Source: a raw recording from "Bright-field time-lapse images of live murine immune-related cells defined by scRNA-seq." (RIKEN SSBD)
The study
The depositors filmed single live mouse cells in bright field, then isolated each with an automated cell picker and profiled it by single-cell RNA sequencing, which gave its type. One set covers three cell lines (T cell, leukemia, hematopoietic progenitor), apparently imaged as a mixture (inferred from the file name); another covers primary blood CD4+ T, CD8+ T and B cells.

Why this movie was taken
It is one of many single-cell recordings pairing label-free images with a sequencing-based identity. This cell was assigned to the hematopoietic progenitor line. No treatment, stimulus or control is recorded; medium, temperature and substrate are unknown. Greyscale transmitted light, Nikon Ti2-E inverted microscope, 20x objective, one focal plane; brightness is optical contrast and depends on focus, not a reporter. 30 frames, 1 min apart, 0 to 29 min. The field is a 32 x 32 µm crop, enlarged 4x to 0.08 µm per pixel, with fixed contrast and no frames dropped or averaged. The crop appears re-centred on the cell in each frame (inferred), so travel across the dish cannot be read. It was not chosen for any event and may be uneventful.

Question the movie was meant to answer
What do the outline, size and internal bright-field texture of a single cell of this line look like, and do they change over 29 min?

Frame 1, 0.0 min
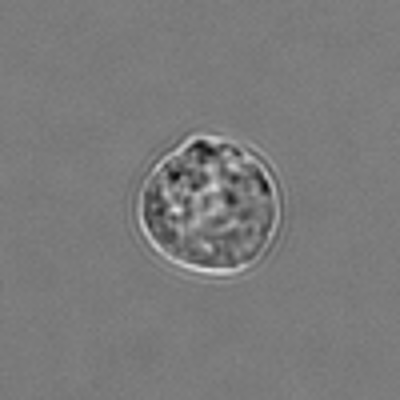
This is a single living mouse cell from a hematopoietic progenitor line, a proliferating blood precursor that normally lives in suspension. In such cells, a contractile actin-myosin cortex under the plasma membrane works against internal pressure to keep the body round, and where the cortex weakens or actin polymerises locally, the surface bulges. A large nucleus typically fills much of the volume, with mitochondria, vesicles and granules packed around it. Nothing is labelled, so contrast comes from refractive-index differences and focus. The recording asks whether outline, size and texture hold steady over 29 min in a cell whose identity was later assigned from its RNA.

The cell now appears intact and probably viable: its boundary is continuous, it measures about 11 µm across, and its interior is densely textured rather than emptied or shrunken. It is nearly round but not passive-looking, because one side carries a low, broad shoulder, perhaps a small bleb or the start of a ruffle; a single frame cannot say whether it is growing or retracting. The strongest dark spots cluster in that half and along the nearby edge, possibly organelles or vesicles crowded there, whereas the opposite half is smoother and may hold the nucleus. No nuclear border, condensed chromosomes or cleavage furrow can be made out, so its cell-cycle stage stays open.

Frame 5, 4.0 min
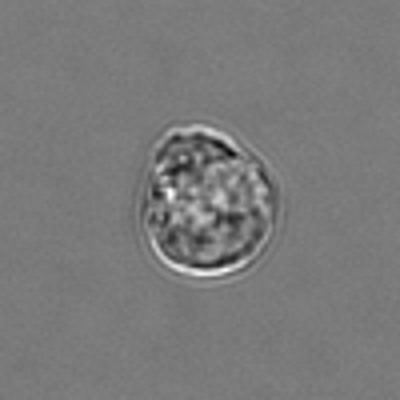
The progenitor is actively remodelling its surface, and the bulging stays mainly on one side of the cell. The initial shoulder broadens by 1 min. By 2 min a rounded lobe bulges from the adjacent flank, by 3 min a granular lobe is set off by a sharp notch, and by 4 min a broad cap occupies the shoulder's original side while the opposite pole stays smoothly curved.

Actomyosin contraction probably drives cytoplasm out where the cortex is weak, and a rebuilt cortex then pulls it back. Actin-driven ruffling or rolling of a lopsided cell could look similar. Blebs in other cells often grow and retract within a minute or two, so one-minute sampling cannot show whether one lobe travels or several replace each other.

The cell now measures about 10 by 12 µm, so it has changed shape without obvious swelling or shrinkage. Its texture also reshuffles every minute through organelle movement, rotation or focus, so the smoother half noted earlier is not a reliable nuclear location.

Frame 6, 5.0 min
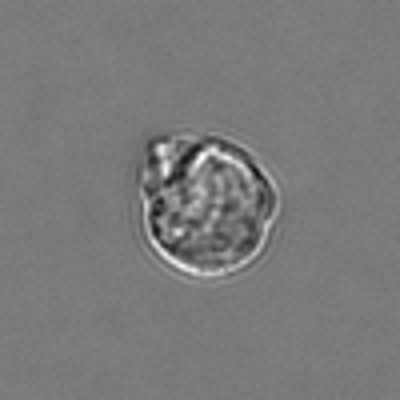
The progenitor has now built two kinds of protrusion on its active side, while the opposite pole stays smooth and round. Where the broad cap was at 4 min, a small granular lobe sits beside the main body across a dark gap that looks like a deep cleft. Next to it, a thin, nearly organelle-free crescent wraps the neighbouring flank and ends at a distinct notch. A faint outer edge bridges the mouth of the gap and continues into the crescent, so lobe and crescent may share one raised membrane, with organelles gathered at one end.

The crescent looks like a bleb: in other cells, membrane lifting off the cortex first fills with clear fluid cytoplasm, while the old cortex can briefly hold organelles back. The sharp, angled line beneath it may be that old cortex, although a thin actin ruffle folded over the body, or an edge at another focal depth, could look the same. The granular lobe has organelles in it, so that part is probably older or has a wider opening to the body.

With the lobe included, the cell spans about 11 by 12.5 µm, little different from 4 min and consistent with redistribution of cytoplasm rather than swelling. The gap lies off to one side and does not encircle the cell, so it gives no evidence of division.

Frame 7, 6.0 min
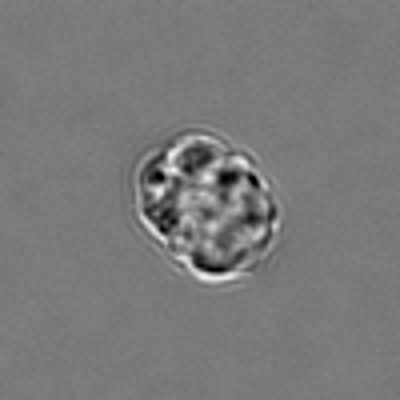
The progenitor's surface activity is no longer confined to one side: within a minute, the pole that had stayed smooth gains a blunt bulge set off by a shoulder, and the outline becomes scalloped around much of the cell. The thin clear crescent is gone. A rounded lobe with a bright rim now sits near its former site, while the granular lobe's side has become a broad shoulder packed with dark spots, its deep cleft no longer distinct.

The crescent's loss within a minute fits a bleb that was retracted or refilled by cytoplasm as its cortex rebuilt, with pressure pushing out weak spots elsewhere. Rolling of an already lopsided cell could also bring lobes to the quiet pole. The coarser, stronger interior contrast may partly reflect a focus shift, so it is weak evidence of organelle rearrangement.

Widespread blebbing can also accompany apoptosis, but the cell still spans about 10 by 12 µm, without clear shrinkage or detached fragments. Whether the lobes resolve will be more telling.

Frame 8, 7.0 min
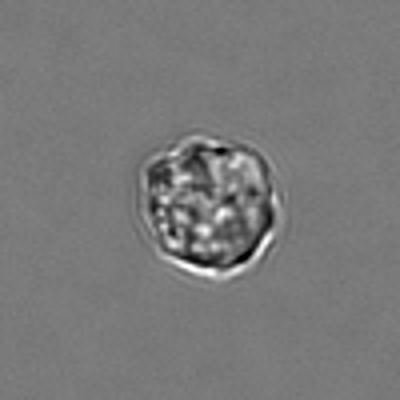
The progenitor has pulled most of its lobes back into one compact body within a minute, so the scalloping at 6 min was reversible. The rounded, bright-rimmed lobe has flattened to a low bump beside a shallow notch, and the blunt bulge at the formerly quiet pole has merged into a broad, slightly angular edge.

This is what bleb retraction would produce: in other cells, actin and myosin reassemble under the detached membrane and draw it in. The straighter facets probably reflect a cortex under uneven tension, although rotation could also have turned lobes out of profile.

Recovery without fragments or obvious shrinkage, at about 11 µm across, weakens the apoptotic reading but does not exclude it. The interior now shows finer granules spread through most of the cell, with the dark spots no longer packed into one shoulder. Organelles may have mixed back as the lobes emptied, but a focus change could contribute, and no nucleus can be identified.

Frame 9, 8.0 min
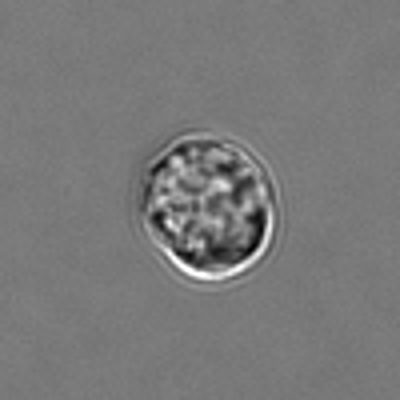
The progenitor has returned almost to a smooth, rounded form: the low bump and notch left at 7 min have gone, and the angular edge at the opposite pole is now an even curve. Loss of these last irregularities probably means the cortex has re-formed beneath the retracted membrane and tension has evened out, letting internal pressure round the cell.

The smoothing is not complete. One flank stays flattened, and a faint double contour runs along another, possibly a very shallow clear bleb or membrane fold, although the cell's curved edge seen slightly out of focus could look the same.

At about 10 by 11.5 µm, the cell completed this cycle of lobes without obvious volume loss or fragments, which further favours reversible blebbing over apoptosis. Its granular interior has rearranged again, with dark material along the rounded pole, but organelle movement, rolling and focus remain inseparable. Rounding alone does not indicate mitosis, since no condensed chromosomes or furrow can be identified.

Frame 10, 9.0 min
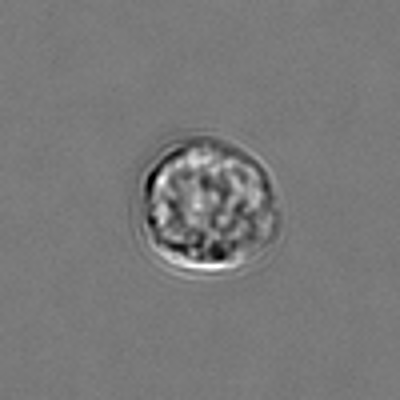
The progenitor's rounding at 8 min was a brief pause. The pole that had been evenly curved is now flatter, and a low, pale shoulder has appeared on the flank beside it. The cell shortens along its former long axis and widens slightly, to about 11 µm each way, so cytoplasm has probably been redistributed with little volume change.

The shoulder contains only faint texture and lies outside a darker, irregular inner boundary. That fits a new shallow bleb, with membrane lifted off the cortex and organelles still mostly held back. A thin ruffle, or part of the cell lying at another focal depth, could look the same, especially as the edge contrast is weak there.

The faint double contour seen at 8 min is no longer distinct, so that possible fold was short-lived or depended on focus. Dark material still lies along the flattened pole, but the rest of the interior has rearranged again, without revealing a nucleus or any sign of division.

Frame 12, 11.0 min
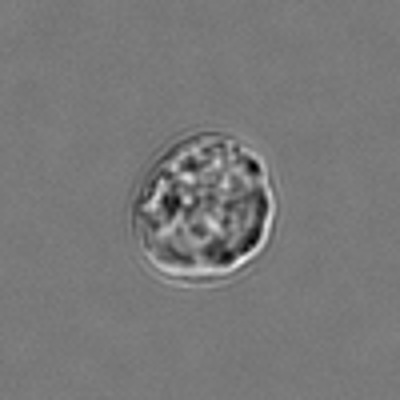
The progenitor loses the pale shoulder seen at 9 min within a minute, then deforms elsewhere. By 10 min a nearly straight facet occupies that flank and the outline is faintly polygonal. By 11 min the same side is curved again with a shallow dip farther along it, while the opposite flank carries a blunt corner and a low, pale bulge.

The shoulder's brief life fits a small bleb drawn in by a rebuilt actomyosin cortex, and the facets probably mark cortex under uneven tension. The new pale bulge may be another shallow bleb, with organelles held behind the irregular inner boundary beside it. Rolling of the cell could bring similar features into profile.

Dark material lines the facet side by 11 min after looking finer and more dispersed at 10 min, though focus probably contributes to that swing. The cell still spans about 11 µm, so low-amplitude remodelling continues without clear swelling, shrinkage, fragments or a furrow.

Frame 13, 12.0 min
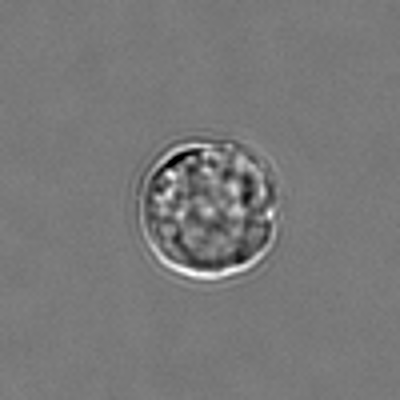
The progenitor rounds up again within a minute, to about 11 µm each way. The blunt corner and pale bulge on one flank are replaced by an evenly curved edge, and the facets along the other side are mostly smoothed out. A re-formed cortex under more even tension would do this, as proposed for the rounding at 8 min, so the cell seems to alternate between deforming and near-spherical states.

Remodelling has not stopped. The flank opposite the lost bulge now has a weakly outlined, pale margin outside a row of dark spots, ending at a small bright notch. This may be a new shallow bleb holding back organelles, with the notch marking its edge. Rolling could instead have carried the old bulge round, but the dark material did not shift with it in any simple way.

A smoother rounded area bordered by a dark arc could be the nucleus, though one focus-dependent frame cannot establish that.

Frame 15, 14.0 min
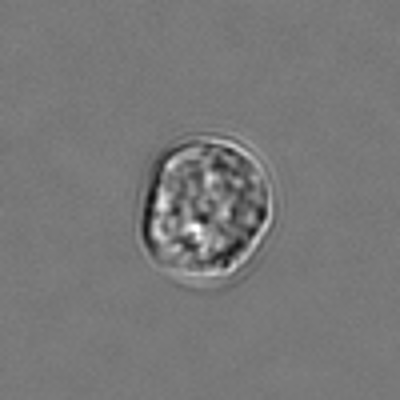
The progenitor leaves its rounded state again and probably starts a new bleb at the pole that was smoothly curved at 12 and 13 min. By 14 min a pale, nearly organelle-free crescent, a little over 1 µm deep, caps that pole outside a flat, bright line. As with the crescent at 5 min, this fits membrane lifted off the cortex by fluid cytoplasm, with the line marking the old cortex, though a thin ruffle or out-of-focus edge could look similar.

The earlier pale margin followed a different course: by 13 min its notch had faded and dark and bright granules lay close to the edge there, as if organelles had refilled a shallow bleb while it was drawn in.

Two long facets beside the new crescent suggest uneven cortical tension, perhaps contraction pushing cytoplasm toward a weak spot. With the crescent the cell spans about 10.5 by 12 µm, so it has lengthened toward that pole while narrowing slightly, without clear volume change. The possible nucleus noted at 12 min does not persist recognisably, so that reading is weakened.

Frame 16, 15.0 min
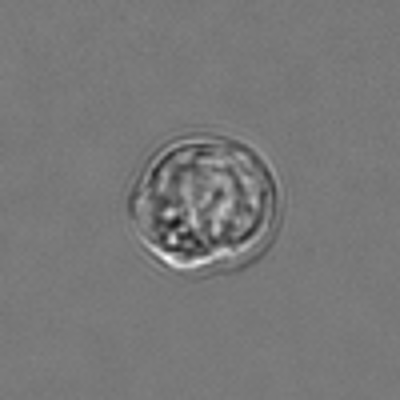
The pale crescent on the progenitor's surface, probably a clear bleb, now lies farther round the cell. The crescent that capped one pole at 14 min is replaced there by a blunt, granule-packed corner, while a similar pale crescent covers the neighbouring flank that was a straight facet, outside a stepped bright line and a dark inner contour.

One bleb may have travelled sideways, with membrane peeling off the cortex at its front while a rebuilt cortex and returning organelles closed it behind. Such circling blebs, called circus movements, are known in other cells. Retraction of one bleb and birth of another, a thin actin-driven sheet shifting along the edge, or rolling of the cell would look the same at one-minute sampling.

On the opposite flank, a second small pale shoulder breaks the outline. The cell's long axis has turned by roughly a right angle, but it still spans about 11 by 12 µm, so volume probably held. Strongly refractile granules cluster behind the blunt corner; the smoother remainder could contain the nucleus, though softer focus may contribute.

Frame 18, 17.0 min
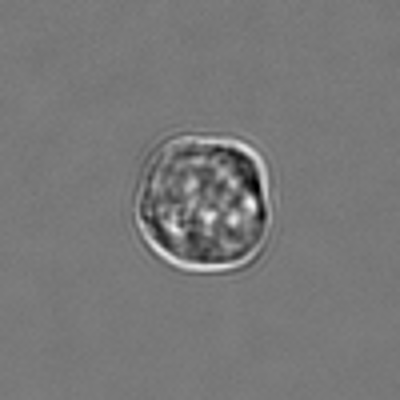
The progenitor has probably filled and drawn in the clear bleb seen at 15 min, and its most prominent bulge now lies farther round the cell. By 16 min the pale crescent is replaced by a rounded lobe with granular contents, as expected if organelles pass the old cortex and a new one assembles under the membrane. The small shoulder on the opposite flank is by then reduced to a notch. By 17 min the lobe has merged into a smooth, rounded pole.

The flank next to that lobe was flat to slightly indented at 16 min, but now carries a blunt corner lined with dark material and bounded by a shallow notch. This continues the direction of the 14 to 15 min shift, modestly supporting a circling bleb. However, no clear crescent leads it, so a separate protrusion or rolling remains possible.

The cell is more compact in outline, about 11 µm each way, but one focal plane cannot distinguish volume loss from a change in height. No fragments or furrow appear.

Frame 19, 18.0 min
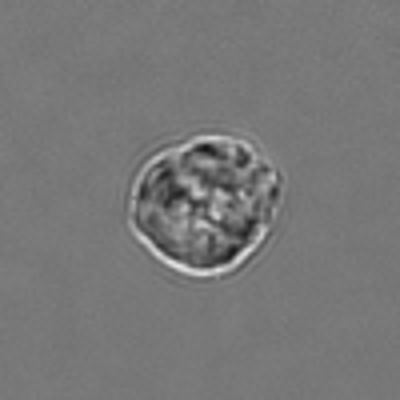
The progenitor bulges again over a broad stretch of its surface. The blunt, dark-lined corner seen at 17 min is replaced by a low cap containing dark patches and set off from the neighbouring flank by a shallow dip. Beside it, roughly where the notch lay, a second, weakly outlined lobe extends about 1 µm beyond the earlier edge.

Dark and bright granules already lie inside this lobe. If it is a bleb, organelles probably entered it within the minute, either through a broad opening or after a clear phase missed between frames. A ruffle, or part of the cell rolling into profile at another focal depth, could also explain its faint edge. Two adjacent bulges fit several weak cortical sites at least as well as one circling bleb.

The opposite side remains smoothly bounded. The cell's outline is now about 11 by 12 µm, slightly larger than at 17 min, so that compact outline did not mark progressive shrinkage. No fragments or furrow appear.

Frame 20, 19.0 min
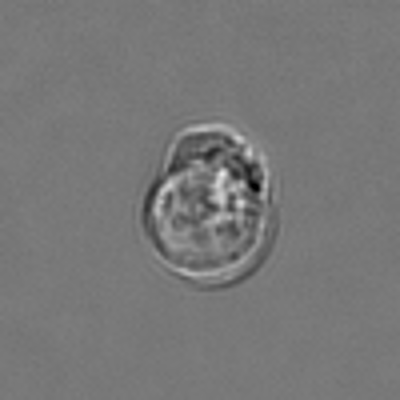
The progenitor pushes out one large cap and, around the opposite side, a thin margin, changing more in this minute than in most earlier intervals. The low cap seen at 18 min now stands about 3 µm above a rounded body, with a sharp notch on one flank. The weakly outlined second lobe has been drawn in or merged into the cap's granular side.

Cytoplasm probably flowed through a wide opening in the cortex. The cap's smooth, organelle-poor part fits recent fluid filling, while dark granules crowd its base and the opposite flank, perhaps organelles entering. Actin-driven protrusion, or rolling that brings the lobe into profile, remains possible.

The pale margin is a little over 1 µm deep and lies outside the body's bright edge around the opposite pole. It may be a shallow clear bleb or a thin actin-driven sheet lying at another focal depth. Another cell of this line, filmed in the same study, shows a knob on one side of the body and a broad, thin sheet on the other. The body's changed edge contrast means that a focal effect cannot be excluded here.

The cell is elongated, about 11 by 13 µm, though its volume cannot be judged from one plane. The notch is one-sided, so it is not a convincing cleavage furrow.

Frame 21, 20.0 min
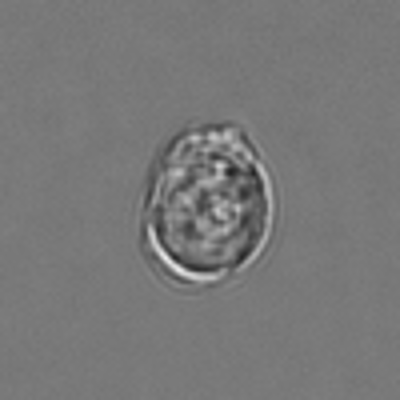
The progenitor has filled its large cap with granular cytoplasm within a minute. The stretch that was clear at 19 min now carries fine granules right up to its tip, and the sharp notch on its flank has opened into a shallow slope, leaving an egg-shaped cell. This is the expected sequel to a clear bleb: organelles pass the old cortex, and a new actomyosin cortex can then assemble under the membrane. Whether the cap is also being drawn in cannot be said, because the cell is no shorter than before. Rolling or a focus change could contribute, since the large dark patches at the cap's base have also broken up.

The pale margin around the opposite pole has shrunk to a double contour along the flank below the former notch, and the pole itself has a crisp edge with small steps. A shallow bleb or thin sheet may have been drawn in there, but the altered edge contrast keeps a focal explanation at least as likely.

The cell measures about 10.5 by 13 µm, with no fragments. The notch's softening further weakens any furrow reading.

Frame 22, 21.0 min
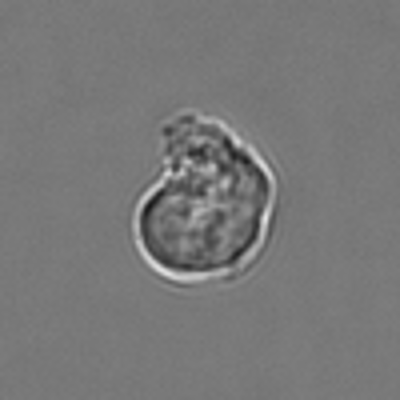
The progenitor becomes strongly lopsided, with a rounded body and a narrower, organelle-packed protrusion about 5 µm wide at the pole that carried the cap. The cap has narrowed and extended rather than been absorbed, with a deep concavity on one flank and only a shallow step on the other.

The protrusion's knobbly, granular margin on the concave side differs from the smooth edge of a fresh clear bleb. Its membrane may be crumpling as cortex contracts beneath it, or actin may be forming small ruffles. Coarse granules fill the protrusion and its base while the body is finer-textured, perhaps because the nucleus occupies the body. Cultured human blood progenitors can polarise into a leading edge and a rear uropod (PMC2794375), and this protrusion could be such a rear, but the re-centred crop cannot show migration.

The cell spans about 11 by 13.5 µm. The more continuous bright edge suggests a focus change, so its larger outline need not mean swelling. No fragments have detached.

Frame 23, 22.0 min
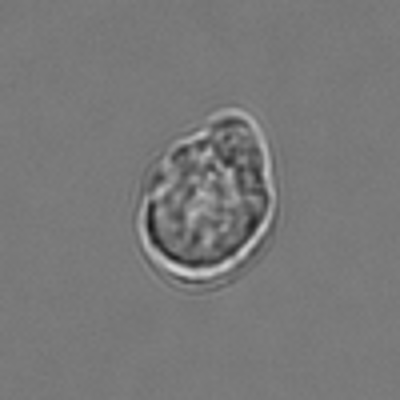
The progenitor keeps one protruding pole but changes its form within a minute: a smooth-edged lobe about 4 µm wide replaces the knobbly protrusion, while the rounded body opposite stays evenly curved. The lobe rises about 35° round from the old site, on the flank that had only a shallow step. The deep concavity on the other flank has filled out to a gentle slope, leaving an egg-shaped cell.

The simplest reading may be that the cell turned and carried the protrusion with it, because the interior pattern also matches best after a turn of about 30° in the same direction. That match is weak, and the outline changed too, so contraction could instead have drawn in the crumpled membrane and pushed cytoplasm into a neighbouring stretch of weaker cortex. Granules already occupy the lobe, so any clear phase was missed or the opening is wide. A small notch where the lobe's edge overlaps the slope may mark its boundary.

Lower on the filled flank, a faint bulge holding a dark spot interrupts the bright edge, perhaps a second, small bleb. The knobbly margin was short-lived, but the protruding pole was not, so a changeable front-rear polarity stays possible. The cell spans about 10.5 by 14 µm, without clear swelling or detached fragments.

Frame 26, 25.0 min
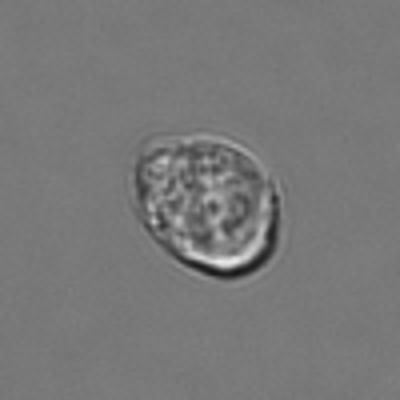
The progenitor shifts from bulging at one pole to bulging at both, reaches its greatest length so far, then draws back into a compact oval. At 23 min the smooth lobe broadens into a granule-packed cap, while a pale margin about 2 µm deep extends from the quiet opposite pole, stretching the cell to about 10 by 15 µm. Wavy lines inside that margin suit a folded ruffle or thin actin-driven sheet at least as well as a clear bleb. By 24 min the granular pole is knobbly again, and a smooth-rimmed lobe with dark contents stands at the other end of the same straightened flank. By 25 min both have merged into the body. Contraction along that flank could have squeezed cytoplasm toward both ends before rebuilt cortex pulled the lobes in, although rolling could contribute.

Coarse granules remain on one side, opposite a finer-textured body. A granular pole facing a thin sheet recalls the front-rear layout of a polarised blood progenitor, but here it falls apart within two minutes and migration is unreadable.

At 25 min the cell spans about 10 by 13 µm without fragments or a furrow. Reversed edge contrast signals a focal change, so neither volume nor the small ringed dark spot, possibly a nucleolus, can be judged.

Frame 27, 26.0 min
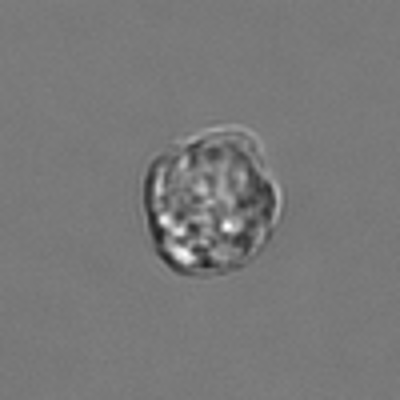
The progenitor has rounded its main body to about 11 µm across and probably pushed out a new clear bleb, on the flank next to the pole that was knobbly at 24 min. The bleb rises about 1.5 µm from a flank that was smoothly curved at 25 min. Its thin-edged, nearly organelle-free crescent lies outside a dark, continuous inner contour, probably the old cortex still holding organelles back. As the cell shortened along its former long axis, contraction could have driven fluid cytoplasm to this weaker stretch, although a ruffle or rolling could look similar.

A shoulder and shallow dip flank one end of the crescent, and a notch marks the other. Beyond the notch, a narrower pale margin may be a second shallow bleb or just the focal edge.

Strongly refractile granules now lie mostly in the half opposite the crescent, but edge contrast has changed again, so focus probably contributes. The ringed dark spot seen at 25 min is no longer recognisable, weakening the nucleolus reading. No fragments or furrow appear.

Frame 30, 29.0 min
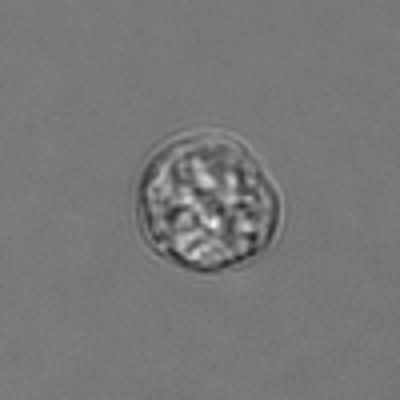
The progenitor goes through another cycle of bulging and rounding, ending near-spherical at about 11 µm across. By 27 min the clear crescent seen at 26 min has shrunk to a low, angular ledge, probably a bleb being drawn in. A thin pale margin meanwhile outlines the opposite pole, either a shallow bleb or the focal edge. By 28 min the cell has stretched to about 10 by 13.5 µm, with an organelle-poor cap near the earlier crescent, as if cortical contraction along the flanks pushed fluid cytoplasm there. By 29 min the cap has largely merged into the rounded body, leaving a thin pale rim on its side and a blunt corner on one flank.

Across the recording, the outline changes from minute to minute, yet the cell repeatedly returns to about 11 µm without detached fragments or a furrow. This favours a living cell with an active cortex over progressive apoptosis: in human embryonic stem cells, blebs of healthy cells retract in about 22 s on average, whereas apoptotic blebs take about 64 s and some persist for minutes (PMC6414319). Rolling remains possible. Texture also changes constantly, and at 28 and 29 min the bright edge is at its weakest, so focus contributes and texture reveals neither stable organelle positions nor a nucleus.

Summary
This hematopoietic progenitor behaved as a living cell with a restless surface. Its shape probably reflects a contest between internal pressure and actomyosin cortex: membrane lifts where the cortex is weak, cytoplasm and then organelles enter, and a rebuilt cortex draws the lobe back. Some of the thin pale margins could instead be actin-driven sheets. These mechanisms come from other cells; the movie shows only the shapes.

From 0 to 5 min bulging stayed mainly on one side, with a clear crescent and a granular lobe at 5 min. The outline became scalloped by 6 min, then smooth and rounded by 8 min. Low bulges and facets followed, with rounding again at 12 min. Clear crescents appeared on neighbouring stretches at 14 and 15 min. The largest deformations came later: a cap at 19 min that held granules by 20 min, a narrow knobbly protrusion at 21 min, the greatest length at 23 min with a pale margin opposite a granular pole, bulges at both poles at 24 min, and a renewed elongation at 28 min. The cell ended nearly round at 29 min. No division or detached fragments were seen.

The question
The movie answers partly. The outline clearly changes: the cell is compact and rounded at 0, 8, 12 and 29 min, carries a clear crescent at 15 min, is egg-shaped at 20 min and strongly lopsided at 21 min. Size in projection shows no lasting trend: it measures about 11 µm across at the start and end. The long axis reaches about 15 µm at 23 min, and the outlined area rises by roughly a tenth at 21 to 24 min before falling back, but one plane cannot give volume. The interior is densely granular and its pattern is rebuilt every minute: after allowing for rotation, one frame usually resembles the next hardly more than a distant one, whereas a quiet leukemia cell from the same study keeps its granule pattern from minute to minute. Focus, rolling and organelle movement cannot be separated, and no nucleus is reliably identified. One cell cannot show what is typical of this line. Of three others of the line, one had milder outline changes and two formed knobs and thin sheets; a T cell also bulged, so a restless outline does not by itself identify the line.

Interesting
1. The clear crescent lay on neighbouring flanks at 14 and 15 min, with a blunt corner farther round at 17 min. This could be one bleb circling the cell. Confidence is low, because separate blebs or rolling would look similar, and blebs in other cells can form and retract within half a minute (PMC6414319). Imaging every 1 to 2 s with membrane and F-actin labels would distinguish them.

2. The cell stretched further after 19 min (up to about 15 µm) than before (12 to 13 µm), yet rounded again. Cortical contractility may have risen, the cell may have begun to polarise, or imaging may have stressed it. The difference is fairly clear, its cause unknown. Varying light dose, inhibiting ROCK or myosin II, and adding a viability dye would test this.

3. From 19 to 24 min one pole stayed prominent and became granular, knobbly at 21 and 24 min, and faced a thin pale margin at 19 and 23 min. It could be a bleb that filled and crumpled, or a transient front-rear polarity with a uropod, as cultured human blood progenitors can form (PMC2794375). Another cell of this line also showed a knob opposite a broad thin sheet, which makes polarity plausible, but confidence stays low. Between 21 and 22 min the cell may have turned by about 30°. Uncropped tracking with labelled myosin and F-actin, a uropod marker such as CD44 and a nuclear dye would help decide.

